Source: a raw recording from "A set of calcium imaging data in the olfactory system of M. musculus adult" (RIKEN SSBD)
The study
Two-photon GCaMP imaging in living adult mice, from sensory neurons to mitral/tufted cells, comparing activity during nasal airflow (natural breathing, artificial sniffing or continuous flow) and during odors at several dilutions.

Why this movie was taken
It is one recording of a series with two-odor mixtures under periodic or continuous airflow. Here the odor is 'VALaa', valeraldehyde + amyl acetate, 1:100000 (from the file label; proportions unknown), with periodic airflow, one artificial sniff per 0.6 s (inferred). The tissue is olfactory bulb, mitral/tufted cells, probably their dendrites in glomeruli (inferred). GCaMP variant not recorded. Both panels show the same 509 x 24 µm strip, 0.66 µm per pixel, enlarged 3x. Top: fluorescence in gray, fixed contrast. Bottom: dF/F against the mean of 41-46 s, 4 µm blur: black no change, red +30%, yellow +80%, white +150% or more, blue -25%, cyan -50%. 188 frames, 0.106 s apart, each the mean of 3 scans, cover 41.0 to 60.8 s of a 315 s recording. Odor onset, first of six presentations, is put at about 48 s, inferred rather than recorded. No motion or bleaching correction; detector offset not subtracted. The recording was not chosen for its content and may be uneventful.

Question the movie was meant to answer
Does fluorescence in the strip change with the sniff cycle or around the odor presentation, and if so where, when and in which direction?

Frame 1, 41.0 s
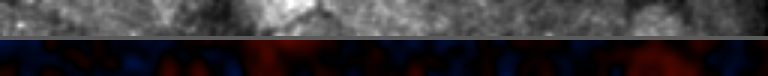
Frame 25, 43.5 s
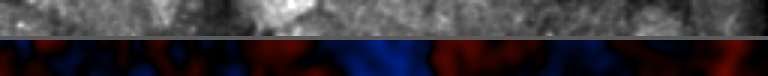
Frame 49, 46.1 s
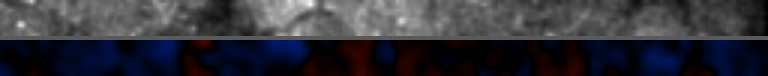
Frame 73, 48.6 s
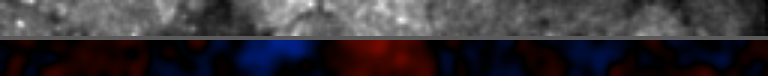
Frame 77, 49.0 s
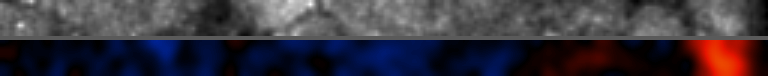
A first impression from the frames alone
Each glomerulus keeps its own phase of the airflow cycle, and that phase resembles its timing during odor. Frames and notes: without odor the brightest region follows the airflow-follower by about 0.2 s and the smaller patch by about 0.3 s. During odor the follower's high is near 49.2 s, and both other regions peak near 49.4 s, with further highs near 50.0 s, again about 0.2 s after the follower. Established knowledge: response latency after inhalation differs between glomeruli. Inference: the phase seen in clean air may predict when a glomerulus answers odor, as if airflow and odor share one timing mechanism. The end glomerulus, which leads in odor but has no clear airflow phase, does not fit easily, and a similar order under continuous airflow in companion recordings argues that sniff timing is not the only cause.

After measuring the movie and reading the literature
Clean-air rhythm phase does not set odor timing
Two patches in a mouse's smell center follow puffs of clean air with different, repeatable delays, but in the two recordings where this could be tested, the patch with the longer delay did not answer an odor correspondingly later.

Mitral/tufted dendrites in a glomerulus are driven by airflow as well as odor. The first reader proposed that a glomerulus's delay in clean air foretells its timing in odor.

The tests that would settle this, correlating phase and latency across many glomeruli or moving the odor valve against the sniff, cannot be run: there is one field, no valve or airflow trace, and only two odor-responding regions with a usable phase.

The clean-air half is real. A follower glomerulus swings by about 20% every 0.599 s in 2 of 2 periodic movies and 0 of 2 continuous ones. The brightest region lags it by 0.195 and 0.177 s, the strong odor patch by 0.312 and 0.321 s. Lateral motion is at most 0.07 µm, and simulated averaging shifts lags by at most 0.003 s. The strong patch is near antiphase, dimming when the follower is bright. Neighboring tissue that ignores the odor has the same lag, so suppression and shared neuropil signal remain untested alternatives.

The odor half fails its one available test. If phase carried over, the strong patch should rise 0.12-0.14 s after the brightest region. It did so in 0 of 2 periodic movies and in 0 of 1000 bootstraps of each. Its half-rise comes 0.02-0.04 s earlier, an order not resolved from simultaneous. Its first odor peak is about 0.19 s ahead of its clean-air phase in both.

Measurements on the reader's side: the brightest region keeps its phase in 2 of 2 movies, although subtracting its ongoing airflow cycle moves its half-rise 0.03-0.06 s earlier, so part of that match is the airflow cycle itself. In movie 20, the strong patch's second odor peak is 0.21 s after the follower, nearer its clean-air phase; in movie 18 it is not. After control subtraction the clean-air gap narrows to about 0.10 s.

Under continuous airflow the order end glomerulus, strong patch, brightest region still appears in 2 of 2 movies. A caveat: the brightest region retains a weak 1.67 Hz component in one of them. Sniffing may gate odor onset: movie 18's cycle is 0.27 s early and its response 0.24 s early, but that is two trials.

The record has no paper. The probable source, Iwata and colleagues 2017, could not be read. A later paper summarises it as stable glomerulus-specific airflow phase, shifted by odor (PMC12506969). What is seen here agrees and adds nothing firm. The predictive link is not supported in the two regions that can test it; other glomeruli are not addressed.

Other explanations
1. Shared timing, clean-air phase predicts odor phase (the reader's). For: B keeps its lag (0.18-0.20 s clean, 0.17-0.21 s during odor), 2 of 2 movies. Against: S fails in 2 of 2; E has no clear phase; the order occurs under continuous flow. B's match may be partly its ongoing airflow cycle: subtracting it moves B's half-rise earlier by about 0.06 s in movie 20 and 0.03 s in movie 18. About 0.08.

2. S's clean-air signal is neuropil, out-of-focus or axial-motion signal. For: c490 tissue without odor response has the same 0.30 s lag. Against: lateral sniff-locked motion is tiny and phase changes sharply at borders. If true, S has no phase of its own and the test of the claim is void, leaving B alone. About 0.3; not exclusive of the best explanation.

3. Sniff gates odor onset without any phase-to-latency map. For: movie 18's cycle is 0.27 s earlier than movie 20's and E onset 0.24 s earlier. n = 2, valve time unknown, valve may be sniff-triggered. About 0.5 as an additional statement.

4. Noise. Lags agree within 0.02 s between two movies. <0.02.

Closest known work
Nearest opened: PMC12506969 (passages), summarising Iwata 2017. Same: airflow-driven glomerulus-specific phase in mitral/tufted cells. Differs: it says odor shifts phase, rather than matching it. Left as new: nothing firm; only that in this field one region shifts and one keeps its phase, n = 1 each.
PMC7378796 (opened): baseline sniff-locking separates tufted from mitral cells, and the classes differ in odor responses; differs: cell type, not glomerulus latency.
PMC6597857 (opened): artificial inhalation; clean air can excite or suppress tufted cells; clean-air responses too rare to compare latencies.
PMC8059884 (opened): the same glomerulus can have different dynamics for different odorants; argues against one fixed phase.
PMC5179112 (opened): sensory-evoked firing falls outside respiratory firing, shifting activity across the cycle; optogenetic input, single units.
PMC13116878 (opened): basal glomerular map partly airflow-driven; the passages read make no phase comparison.

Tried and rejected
Lags raw and with control subtraction: B and S hold, E loses its phase. Null amplitudes at off-sniff frequencies. Lateral motion too small; axial not testable. Earlier half-rise bootstrap had intervals broken by jumping to the second odor peak; repeated with fixed windows, replacing them. Sub-regions of S and B keep half-rise within 0.02 s, except up to 0.06 s for B in movie 17. Subtracting the extrapolated clean-air cycle moves B earlier but does not restore the predicted 0.12 s. 3-scan averaging simulated: the first attempt crashed, the repeat recovers lags of 0.05, 0.18, 0.31 s within 0.003 s. P655 considered as the 'smaller patch': lag 0.02-0.03 s, does not fit. The later five odor presentations are not in the files.

